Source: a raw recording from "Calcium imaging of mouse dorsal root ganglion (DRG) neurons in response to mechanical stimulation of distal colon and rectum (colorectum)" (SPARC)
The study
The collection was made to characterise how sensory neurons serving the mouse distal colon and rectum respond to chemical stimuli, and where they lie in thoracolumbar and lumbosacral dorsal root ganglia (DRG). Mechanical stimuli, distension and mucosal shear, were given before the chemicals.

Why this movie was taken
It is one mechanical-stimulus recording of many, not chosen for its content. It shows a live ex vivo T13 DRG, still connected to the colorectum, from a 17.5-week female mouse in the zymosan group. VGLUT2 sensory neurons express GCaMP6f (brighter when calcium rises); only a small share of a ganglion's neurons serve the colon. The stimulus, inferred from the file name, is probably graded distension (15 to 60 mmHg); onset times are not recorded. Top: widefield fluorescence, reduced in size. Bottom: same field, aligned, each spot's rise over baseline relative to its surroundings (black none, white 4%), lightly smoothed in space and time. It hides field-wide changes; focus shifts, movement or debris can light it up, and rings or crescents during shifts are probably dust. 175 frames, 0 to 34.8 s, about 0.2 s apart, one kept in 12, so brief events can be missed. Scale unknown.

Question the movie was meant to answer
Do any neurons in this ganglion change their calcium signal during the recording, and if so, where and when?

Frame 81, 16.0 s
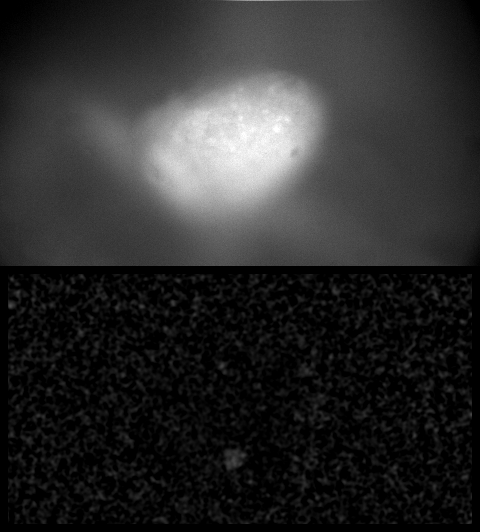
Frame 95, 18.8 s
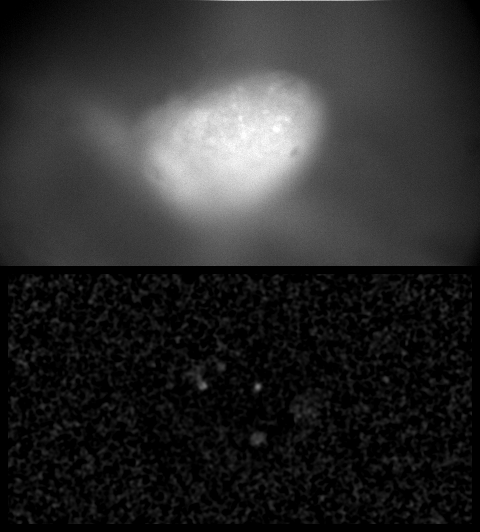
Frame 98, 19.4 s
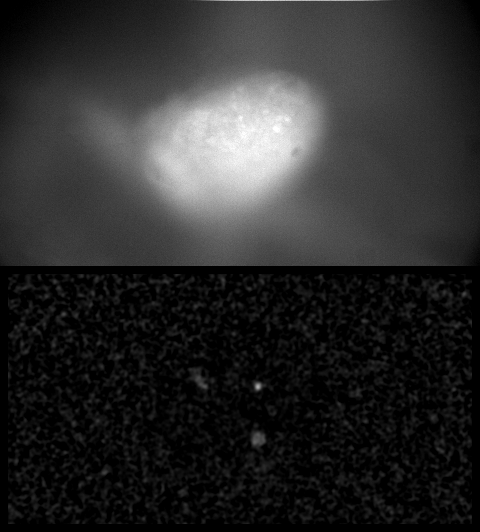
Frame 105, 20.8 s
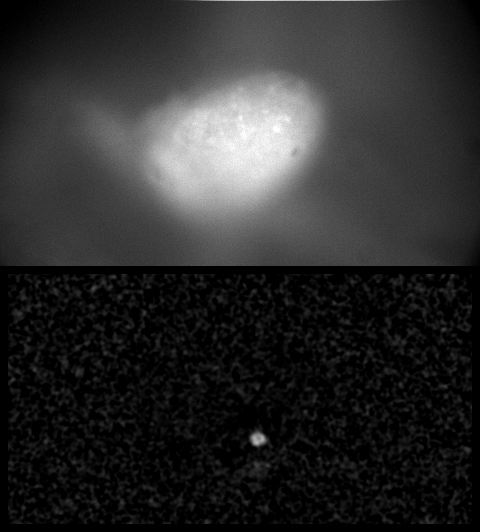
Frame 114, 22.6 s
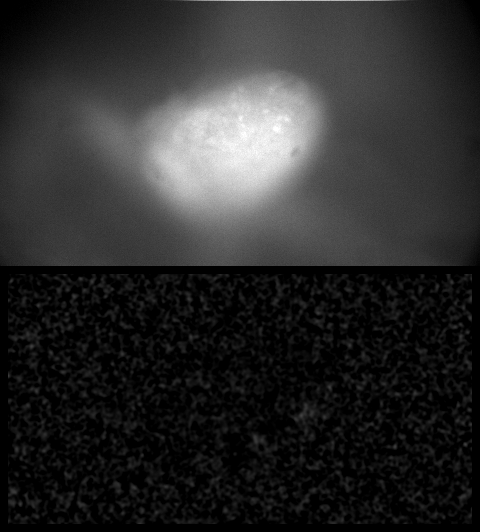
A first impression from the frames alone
Three separated neurons may share a two-pulse pattern near 18.5 s and 19.6 to 20.4 s. My notes treated these cells as independent, but their recorded times line up. The mid-ganglion cell rises at 18.4 s, dims at 19.0 to 19.2 s and peaks at 19.6 s. The deeper nerve-side spot and the deep neuron both first appear at about 18.6 s. The nerve-side spot has weakened by 19.4 s and is bright again at 19.8 s. The deep neuron sags until 19.8 s, then climbs from 20.0 s to a peak at 20.4 s. All three are visible at 18.8, 19.4 and 19.8 s. A shared on-sag-on pattern would suggest a common gut input, such as a contraction or pressure fluctuation, or coupling within the ganglion. Coupled activation of neighbouring DRG neurons is known to increase in inflammation models, although these cells are not all adjacent. Three cells and two pulses can still coincide by chance, and the smoothing in time blurs lags.

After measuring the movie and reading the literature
Three gut neurons overlap but don't pulse together
In one recording of one mouse ganglion, three of three sensory neurons each brightened at least twice within the same three seconds, but their rises did not line up, so the overlap is more likely a shared active period than synchronized or coupled firing.

Three tests this claim needs could not be run: there is no pressure record, no full-rate frames, and no second distension trial in the same focal plane. The cause of the activity is therefore untested.

What is seen is that three of three neurons in this T13 ganglion brighten at least twice between about 18 and 21 s, by 1.5 to 3.6%, in fluorescence not smoothed in time. None of 150 quiet sites shows the same shapes, and the rises survive removal of motion and focus. The focus measure did peak near the deep cell's second rise, but this does not account for it.

The rises do not line up. The nerve-side cell peaks at 18.8 and 19.8 s, and the deep cell is at its trough at 19.8 s and climbs from 20.0 s. Fitted intervals are 0.9 s and 1.4 s, and the deep cell may have three events. The mid cell is in a longer train, with events from 8 to 27.6 s. At lags up to 0.2 s, none of three pairs is individually synchronous, whereas an injected zero-lag partner was found in 200 of 200 trials. The test was not challenged with delayed partners.

One result goes against pure independence. Taken jointly, the three cells overlap more than shifts over the whole record predict (p=0.010 at 0.2 s, 0.001 at 0.4 s). They do not exceed shifts of 0.6 to 3 s, although at 0.4 s the result is marginal (p=0.08 to 0.16). They therefore share an active period of seconds. A shared pulse with delays is not shown and not excluded.

The three-cell pattern appears in none of three other movies of this ganglion; a spot at the nerve-side position is active alone in one. Those are shear trials or another plane, so this is weak evidence. Across active sites, synchronous pairs were near the chance rate in three movies: 2 of 28, 1 of 21 and 1 of 10.

The setting is probably graded distension, since ganglion shifts recur at similar times in both distension movies. No strong shared shift falls in this window, so I cannot tie it to a pressure step. That these are colorectal afferents firing one or a few spikes is inferred.

Display smoothing probably made the overlap look like shared pulses, since all three spots stay lit together in the processed panel. Keeping one frame in 12 could hide finer timing.

The nearest paper I opened, PMC7991386, already describes individual colorectal neurons responding to 5-s pressure steps. No analysis of timing between cells was found there. What remains beyond it is an unproven delayed common drive in three cells of one recording.

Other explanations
1. Common phasic drive (gut contraction or pressure ripple) with a different delay per cell: about 15%. For: joint overlap beyond whole-record shifts; marginal local-shift result at 0.4 s (p=0.08-0.16); mid-B and deep-B lagged correlations. Against: intervals 0.9 and 1.4 s; mid active for 10 s beforehand; jitter tests. Untested: pressure.
2. Coupling inside the ganglion: about 3%. For: none beyond the overlap. Against: 0 of 3 pairs synchronous at up to 0.2 s, cells separated by tens of pixels, B's position active alone in Lyr2_2. One-in-12 sampling cannot test millisecond coupling.
3. Motion, focus or brightness artefact: about 2%. For: focus contrast ranged 3.4% (frame-to-frame SD 0.6%), dipping at 18.0 s and peaking at 20.2 s, where the deep cell rises; motion/focus/drift terms explain 8% (B), 28% (deep) and 32% (mid) of whole traces; a 27-frame fit explained 81% of deep, using a noise-driven sharpness measure and shared slow brightness. Against: 0 of 150 quiet sites match; peaks survive removal of motion and focus.
4. Smoothed, clipped display: it cannot have made the rises, which are in the unsmoothed panel, but it probably made them look shared, since all three spots stay lit at 18.8, 19.4 and 19.8 s. Keeping one frame in 12 limits timing to about 0.2 s and could hide events or fine synchrony.

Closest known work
Nearest, opened: PMC7991386 (most of text). Same preparation, indicator and stimulus; individual afferents responding to distension. Left as new: only the relative timing of three cells in one recording, where no synchrony was shown; nothing of substance.
PMC6513768 (opened, part): same group, lumbosacral DRG; only a few spikes to seconds-long threshold stimuli, transients over 3% per spike. Its Krebs contained nifedipine, which suppresses contractions; the 2021 recipe as read does not list it.
PMC12140901 (opened, passages): adjacent DRG neurons firing together after nerve injury, tied to vessel movement. Differs: in vivo, injury, adjacent, simultaneous.
PMC3791392 (opened, passages): stretch-evoked synchronous transients in varicosities of one rectal axon, not between somata.
Kim et al. 2016, 'Coupled activation of primary sensory neurons contributes to chronic pain': seen only as a citation; searches did not find it; not opened.

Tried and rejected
Synchrony at up to 0.2 s. Treating Lyr1_2 and Lyr2_2 as simultaneous planes: traces at shared sites do not match at any lag to 2 s, so they appear to be separate trials. Motion/focus artefact. First sharpness measure (18.6% range) dropped because resampling noise probably drives it. A check stopped before its focus test, rerun in a check. My earlier wording that nothing was coincident beyond chance was too strong and is withdrawn after a check. Not possible: full-rate traces, pressure alignment. No open copy of the 2016 paper found.

